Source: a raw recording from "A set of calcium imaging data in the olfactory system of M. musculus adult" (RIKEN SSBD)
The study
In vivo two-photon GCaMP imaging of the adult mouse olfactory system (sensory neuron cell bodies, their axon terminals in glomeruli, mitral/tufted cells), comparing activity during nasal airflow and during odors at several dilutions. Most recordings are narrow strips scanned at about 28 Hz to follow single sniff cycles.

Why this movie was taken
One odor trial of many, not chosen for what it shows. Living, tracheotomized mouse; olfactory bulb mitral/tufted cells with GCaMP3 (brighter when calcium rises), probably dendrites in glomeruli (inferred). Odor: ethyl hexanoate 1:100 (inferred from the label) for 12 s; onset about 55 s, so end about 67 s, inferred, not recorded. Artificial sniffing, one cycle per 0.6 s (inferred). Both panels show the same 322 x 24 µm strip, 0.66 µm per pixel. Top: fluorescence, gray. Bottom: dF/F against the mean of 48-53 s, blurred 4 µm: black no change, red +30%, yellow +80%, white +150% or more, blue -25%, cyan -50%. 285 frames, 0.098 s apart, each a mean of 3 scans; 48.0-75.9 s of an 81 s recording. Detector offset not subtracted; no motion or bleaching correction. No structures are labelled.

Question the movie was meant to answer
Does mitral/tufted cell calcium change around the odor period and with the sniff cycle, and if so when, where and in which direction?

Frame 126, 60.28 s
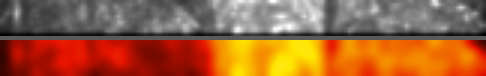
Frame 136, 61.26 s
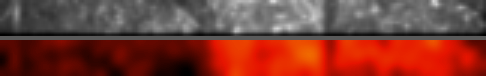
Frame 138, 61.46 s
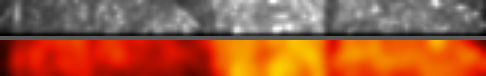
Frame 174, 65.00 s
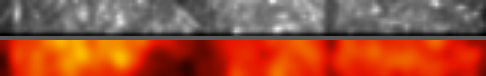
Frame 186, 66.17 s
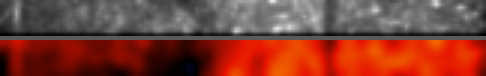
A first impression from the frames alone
One unit bursts slowly and off the shared sniff beat during odor. Seen: this unit surges to about 66% near 58.6 s and to about 70% at 64.6 s. The second climb starts at 64.31 s, while the central territory and its neighbour are in a trough, and it outlasts about two beats. The bordering tufts keep their small regular beat across a sharp slanted edge. Known: external tufted cells can burst intrinsically. Inference: constant odor with pulsed airflow should give a locked, adapting response, so an intermittent network or intrinsic event seems to be released by odor here. Slowly changing sensory drive and disinhibition remain possible.

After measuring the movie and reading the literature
One smell relay station surges at unpredictable times
While a constant smell is pulsed into a mouse's nose, one relay unit in its olfactory bulb swells and fades irregularly and differently on each of four repeats, while its neighbours follow every sniff, although even its surges mostly peak on the shared sniff beat.

Untested first: the cause. Only output calcium was imaged, so input, presynaptic and local origins cannot be separated. This is one territory, one animal, one odor, four trials.

What is seen. The strip holds several sharply bounded territories, most simply neighbouring glomeruli (inference). The others show a strong onset, slow adaptation and a clean 0.60 s ripple. The left one has an onset response and then swells and fades irregularly. In this movie it reaches 65% at 58.6 s and 70% at 64.6 s, as the first reader said. By one threshold it makes 7 slow surges in 4 of 4 trials, against none in the centre or slanted patch. Its thirds move together (r 0.92-0.99). Surge frames keep the same spatial pattern (r 0.97-0.99) with every pixel brighter, which does not look like refocusing. Averaging three scans and blurring cannot make 1-3 s surges in one territory alone (inference).

What came out against the first reading. The surges are not off the beat: 22 of 23 large peaks lie within about a frame of the centre's sniff peak (rotation test p=0.0004), and only 3 of 31 fast rises, including the one at 64.31 s, begin in the neighbours' trough. Size is what varies: large peaks accompany 23 of 72 centre peaks, with per-cycle CV 0.42-0.64 against 0.08-0.12. Odor is not strictly required, since one smaller event follows at 74.2 s, though only in 1 of 4 trials.

What came out against mine. Privacy is incomplete: in trial 1 the slow trace correlates 0.82 with the centre. Pure gain is not established: ripple size tracks slow level in three trials but weakly in trial 2. Timing may be partly stereotyped: pairwise r runs -0.56 to +0.76, the strict shift test gives p=0.23 and the jitter-tolerant ones 0.09-0.12. Shift correlates 0.51 with the unit in trial 1, though shift SD is 0.05 px.

Explanation. Sniff-timed drive with a largely private, wandering gain or background fits best (about 75%). Cross-trial SD/mean is 0.53 against 0.11-0.26 elsewhere, and the excess survives in raw units. Inherited drive (about 45%) is favoured over a local state (about 30%), because tuft calcium closely follows glutamate in the nearest paper opened, PMC8059884. Glomerulus-wide depolarizations are known in slices; known trial variability in vivo is awake and shared across glomeruli. What is left as new is the single-trial, largely private irregularity under fixed sniffing. The source paper was not found. Decisive test: image glutamate or sensory terminals with tuft calcium during fixed sniffing.

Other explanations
1. Intrinsic or network burst released by odor, independent of the sniff (about 10%). For: synchronous; one rise starts in the neighbours' trough; one same-footprint event after odor at 74.2 s (1 of 4 trials). Against: 22 of 23 large peaks are on the beat and only 3 of 31 rises start in the trough. The post-odor event also means odor is not strictly required. None of this size precedes odor in 4 trials.
2. Response programme timed from odor onset (about 7%). For: a mid and a late surge in 3 of 4 trials, late one in the fourth; jitter-tolerant p=0.09-0.12. Against: unjittered p=0.23, pairwise r -0.56 to +0.76. Four trials have little power.
3. Motion, focus or bleaching (about 3%). Against: shifts small, pattern preserved during surges, neighbours do not share them. For: trial 1 shift correlation 0.51, though its shift SD is 0.05 px.
4. Irregular odor delivery or airflow (about 3%). Against: centre per-cycle CV 0.08-0.12, correlation with this unit 0.06-0.33.
5. Push-pull inhibition from neighbours (about 2%). Slow correlations with centre -0.07 to +0.82, with slanted patch +0.06 to +0.73, never clearly negative. Glomeruli outside the strip are unseen.

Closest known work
Nearest opened: PMC8059884 (passages). Same: glomeruli differ in respiratory coupling under one odorant (awake mice), and spontaneous transients appear in glutamate and calcium of one glomerulus. Differs: multi-inhalation responses are trial averages; no passage seen on non-repeating surges of one glomerulus in constant odor.
PMC3610170 (opened in passages): trial variability in mitral/tufted imaging, but awake, correlated across glomeruli, with activity predicted by sniffing.
PMC8664379 (opened in passages): slices; an external tufted cell occasionally evokes a glomerulus-wide long-lasting depolarization, citing Carlson 2000 (PMC6772924, not in the open collection). No odor.
PMC5890244 (abstract opening only): sister cells differ; neuropil here pools them.
PMC6597857, PMC7378796 (abstract openings only): inhalation-linked dynamics and sniff-locking.
Left as new: only the single-trial, largely private irregularity of one territory under fixed artificial sniffing.

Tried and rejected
Motion and refocusing: not supported. Saturation and display scaling: few saturated samples, peaks reproduced from the colour panel, effect kept in raw units. Excerpting: surges were counted by one threshold over the whole post-onset odor period in all four trials, not picked. Averaging: each frame is a mean of 3 scans and the panel is blurred 4 um; that could shift peak times by up to a frame and hide fast bursts, but cannot create 1-3 s surges in one territory only (inference). Single-plane neuropil pools cells, so synchrony of single cells is not shown. Narrow-band phase locking set aside as inflating; the independent-event Rayleigh p of a check (about 1e-7) is replaced by the more conservative rotation test. Stereotyped timing: not significant, underpowered. Push-pull: no negative correlation. The far-left process (x 11-22) partly follows this unit (r 0.21-0.76) but has a weak onset; not pursued.

